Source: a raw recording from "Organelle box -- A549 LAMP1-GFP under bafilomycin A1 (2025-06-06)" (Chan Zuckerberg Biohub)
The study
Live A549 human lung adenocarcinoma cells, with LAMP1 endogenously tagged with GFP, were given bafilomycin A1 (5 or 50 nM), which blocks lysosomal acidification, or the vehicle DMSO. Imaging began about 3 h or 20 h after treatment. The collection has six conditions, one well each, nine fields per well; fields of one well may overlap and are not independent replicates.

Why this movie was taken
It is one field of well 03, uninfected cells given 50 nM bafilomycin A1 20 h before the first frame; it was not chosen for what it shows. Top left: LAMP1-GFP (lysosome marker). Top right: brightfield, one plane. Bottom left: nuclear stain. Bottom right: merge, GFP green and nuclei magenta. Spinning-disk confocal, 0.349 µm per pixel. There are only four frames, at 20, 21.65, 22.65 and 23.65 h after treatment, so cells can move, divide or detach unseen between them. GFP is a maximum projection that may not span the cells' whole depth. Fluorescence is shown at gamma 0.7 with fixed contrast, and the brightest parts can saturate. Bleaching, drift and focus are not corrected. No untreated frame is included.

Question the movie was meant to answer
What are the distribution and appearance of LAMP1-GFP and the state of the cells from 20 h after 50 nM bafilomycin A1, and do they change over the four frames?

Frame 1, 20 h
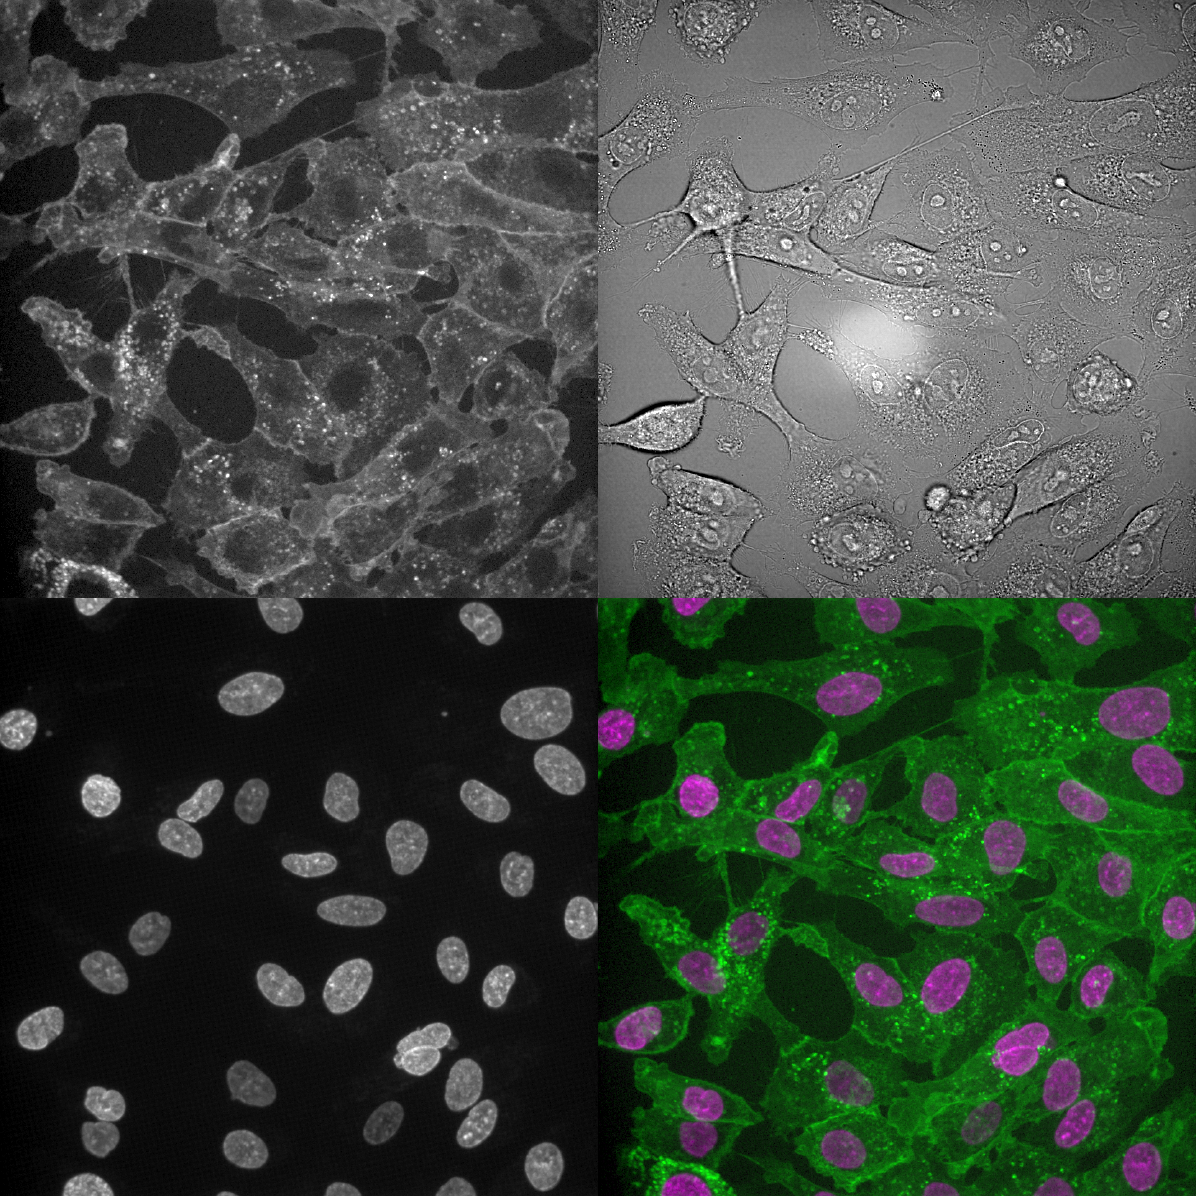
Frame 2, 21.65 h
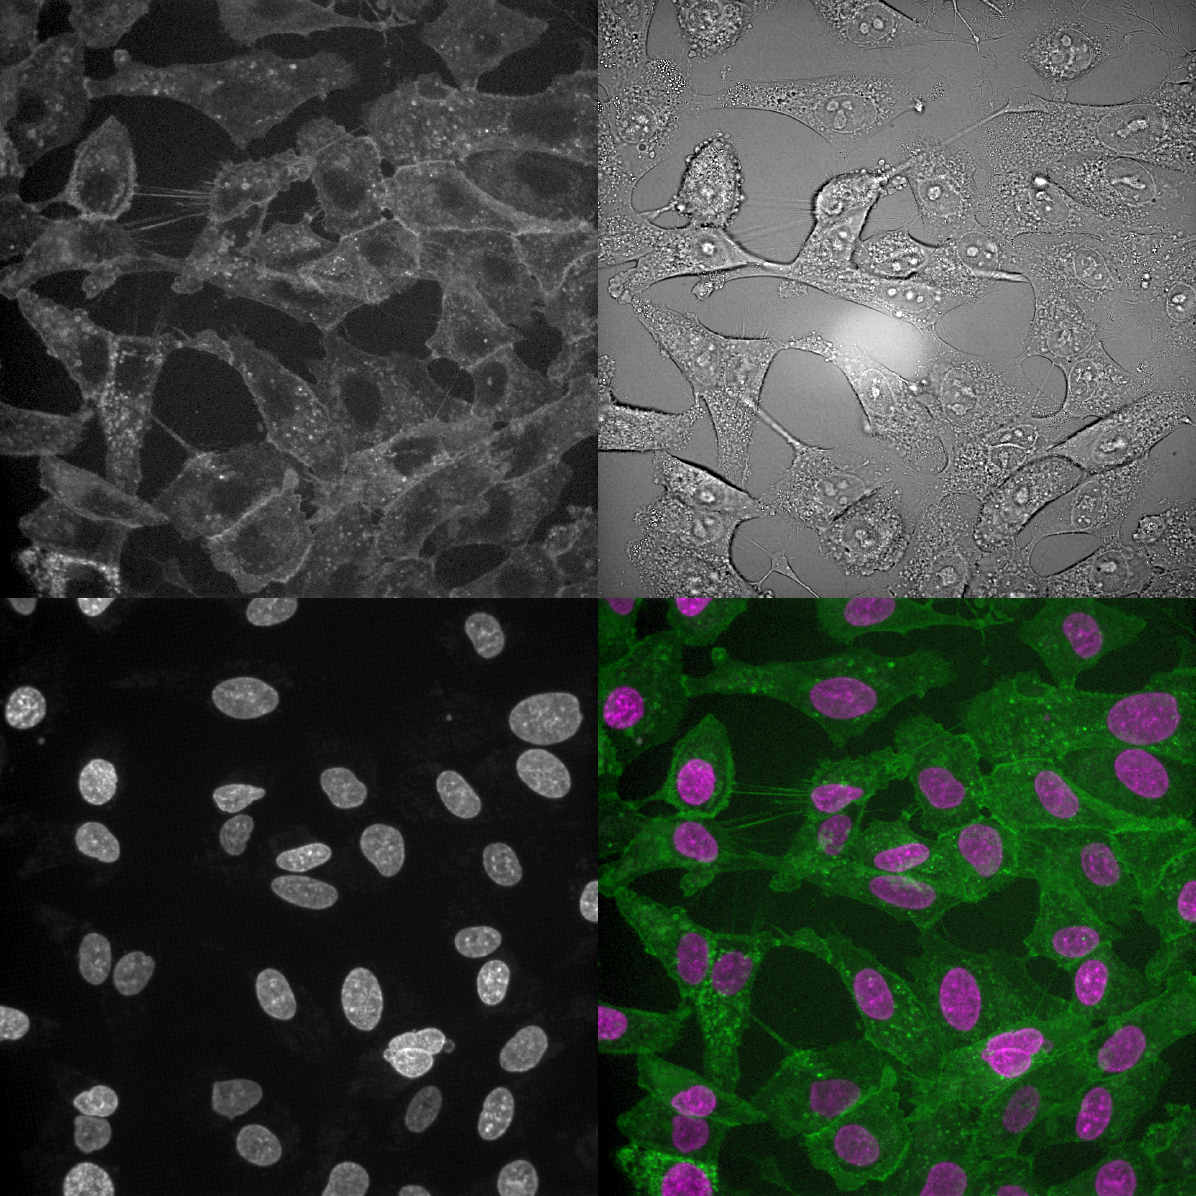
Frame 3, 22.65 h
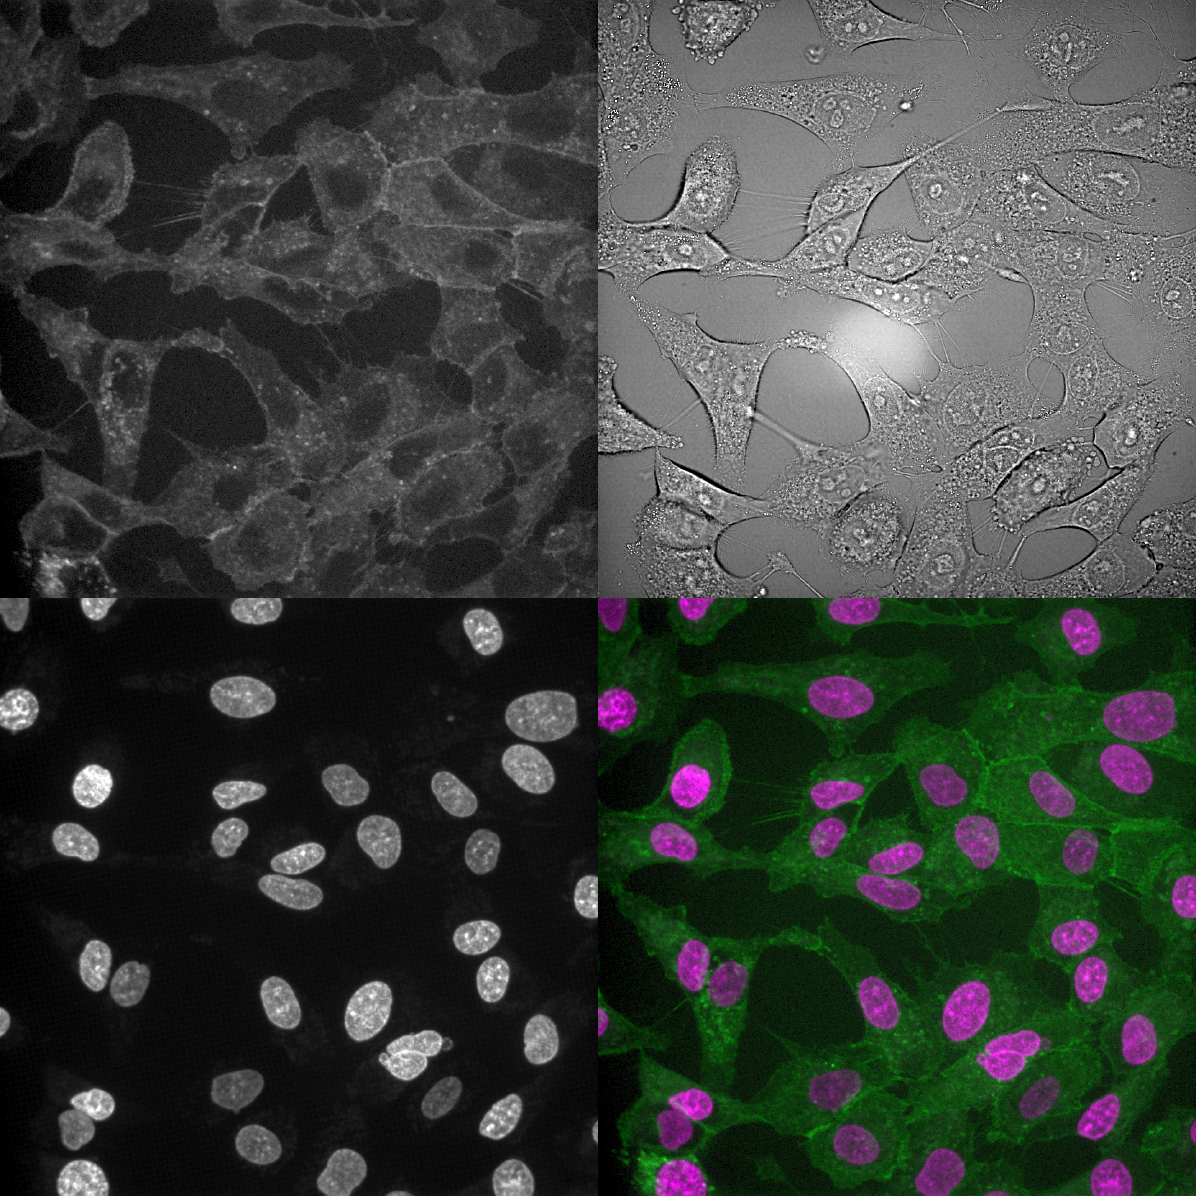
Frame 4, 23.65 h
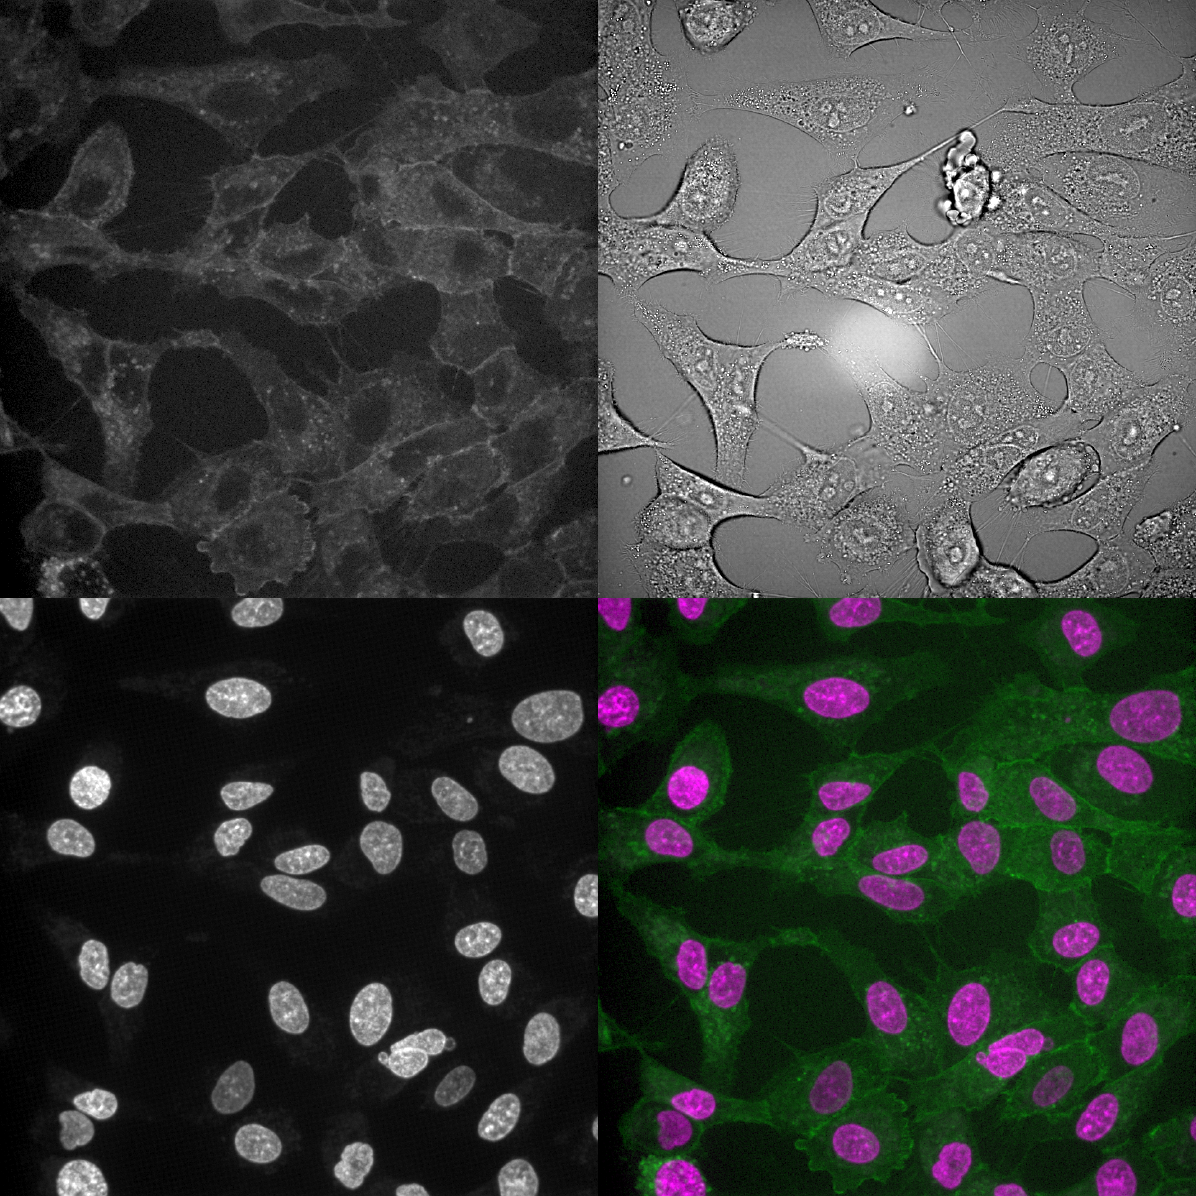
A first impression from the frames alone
Much LAMP1 lies in haze and at margins rather than in perinuclear lysosomes. Seen: strong cell outlines and haze with scattered puncta. From the notes: puncta hold about 18% of cytoplasmic signal here, 29% in DMSO at 20 h, and 5 nM resembles 50 nM. Known: LAMP1 can reach lysosomes by way of the plasma membrane, and V-ATPase block impairs endolysosomal traffic. Inference: slowed endosome-to-lysosome delivery, lysosome exocytosis or raised LAMP1 synthesis could each enlarge the surface pool. The similarity of 5 and 50 nM suggests a saturated response, but there is one well per dose.

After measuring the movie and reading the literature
Long bafilomycin shifts LAMP1 toward cell margins
In the two fields of lung cancer cells measured about 20 hours after a drug that stops lysosomes acidifying, a lysosome protein was brighter at most cell edges and less confined to dots than in one untreated field of the same age; whether it is really on the cell surface, and why, was not tested.

What is missing comes first: there is no surface LAMP1 label, compartment marker, z-stack or replicate well, and the only same-well field opened is out of focus. The claim is therefore about where GFP appears in single fields, not about proven membrane or cause.

LAMP1 normally sits in lysosomes with a small surface share (established knowledge). Twenty hours into 50 nM bafilomycin, LAMP1-GFP outlines cells, filopodia and junctions and forms a granular haze with scattered puncta. Vehicle cells of the same age have compact bright clusters beside the nucleus.

Counted cell by cell, 20 of 21 cells at 50 nM and 15 of 15 at 5 nM fall below the vehicle median in puncta fraction. Among cells with a measurable free edge, 14 of 15 at each dose combine fewer puncta with a brighter edge, against 3 of 12 in vehicle at 20 h and 1 of 14 after 3 h of 50 nM. Edge level is about twice vehicle.

Several results limit this. The populations overlap. A one-pixel blur of the vehicle frame lowers its puncta fraction as far as the 50 nM field, so that number alone could be a focus effect; blur does not brighten edges. The 5 nM edge value depends on background choice. Haze at 5 nM is not clearly raised, so the doses are alike only in part. After 3 h of 50 nM, haze exceeds its vehicle in 13 of 16 cells, and the two vehicle wells differ from each other.

A maximum projection can put top, bottom and side membranes into one plane, so taller or denser cells would look hazier and brighter-edged. It could contribute; a sparse and a dense well showing the same pattern makes it a less likely whole explanation. Only frame 1 was used, so bleaching within the movie is not involved.

Plasma membrane is the likely site of the outlines (inference). Slow rerouting fits the late onset better than prompt exocytosis, but exocytosis, altered turnover and small vesicles remain open.

The record mentions only enlarged lysosomes. The nearest paper opened shows LAMP1 recycling to the surface when Arl8b is lost; bafilomycin papers opened report larger or brighter LAMP1 structures. What is left as new is the apparent redistribution with this drug and time in A549, a new case of a known kind. The search covered open papers and passages only. Surface antibody on intact cells, LAMP1 antibody uptake, washout and replicate wells would settle it.

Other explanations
1. Lysosome exocytosis (about 25%). For: bafilomycin causes lysosomal ATP release within minutes (PMC5893592). Against: no field-wide edge change at 3 h (edge brighter in 7/14 cells). Slow or cumulative exocytosis is not excluded.
2. More synthesis or less degradation of LAMP1 (about 20%, may coexist). For: mean raised in 17/21 cells at 50 nM; published LAMP1 rises. Against: at 5 nM mean is above DMSO in only 7/15 cells while puncta fraction is low in 15/15.
3. Well, density, cell-shape or projection difference (about 15%). For: one well per condition; the DMSO wells differ from each other; taller cells put more membrane into a maximum projection, and a few rounded DMSO cells also have bright rims. Against: seen in both a dense and a sparse 20 h well.
4. Focus. A 1 px blur of DMSO reproduces the puncta fraction, but not the brighter edges; treated edges and filopodia are sharp.
5. Free GFP or pH effect on GFP (about 5%). Against: dark nuclei. The record does not say which end is tagged.
6. ER, Golgi or small endosomes as part of the haze: not excluded.

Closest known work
Nearest: PMC13193097 (passages opened). Loss of Arl8b or TBC1D9B sends LAMP1 to the plasma membrane by Rab11a recycling, independent of lysosome exocytosis. Same: LAMP1 at the surface when lysosomal delivery fails. Differs: gene knockdown, surface level measured by flow cytometry, and no bafilomycin test in the passages returned. Left as new: an apparent LAMP1 shift after 20 h of bafilomycin in A549, with no surface measurement.
PMC5893592 (passages): bafilomycin releases lysosomal ATP; poly(I:C) and ML-SA1, not bafilomycin, shown to raise surface LAMP1; minutes.
PMC11435809 (passages): 5 nM bafilomycin 48 h in TZM-bl brightens LAMP1 structures; contrasts with fewer bright puncta here.
PMC7189491 (passages): bafilomycin increases LAMP1 area and protein; no shift to margins in passages.
PMC12563051 (passages): A549 and HeLa, bafilomycin slows EGFR transit; cargo still reaches Lamp1 compartments.
PMC5703614 (passages): V-ATPase inhibitors enlarge and multiply LAMP1 structures in PC-3.
PMC7178086 (passages): review; bafilomycin raises vesicle release.

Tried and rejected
First segmentation: background inside the cell mask and clustered puncta dropped; discarded. Hand-placed background boxes overlapped cells; their edge/inner ratios (0.44 at 50 nM v 0.69 in DMSO 20 h) ran against a margin excess and are discarded as unreliable, not hidden. Rejected claims: total LAMP1 rises at both doses (only 50 nM); 5 and 50 nM are equivalent (haze 17.2 v 25.5); 50 nM 3 h equals vehicle on every measure, as my first draft said (haze higher in 13/16 cells); puncta fraction alone proves the shift (1 px blur mimics it). A surplus decoded folder (other3) was already present; a check printed its histogram, but I had not opened it and do not use it. Two more movies were refused. The time trend in frames 1-4 is not interpreted because every well dims.

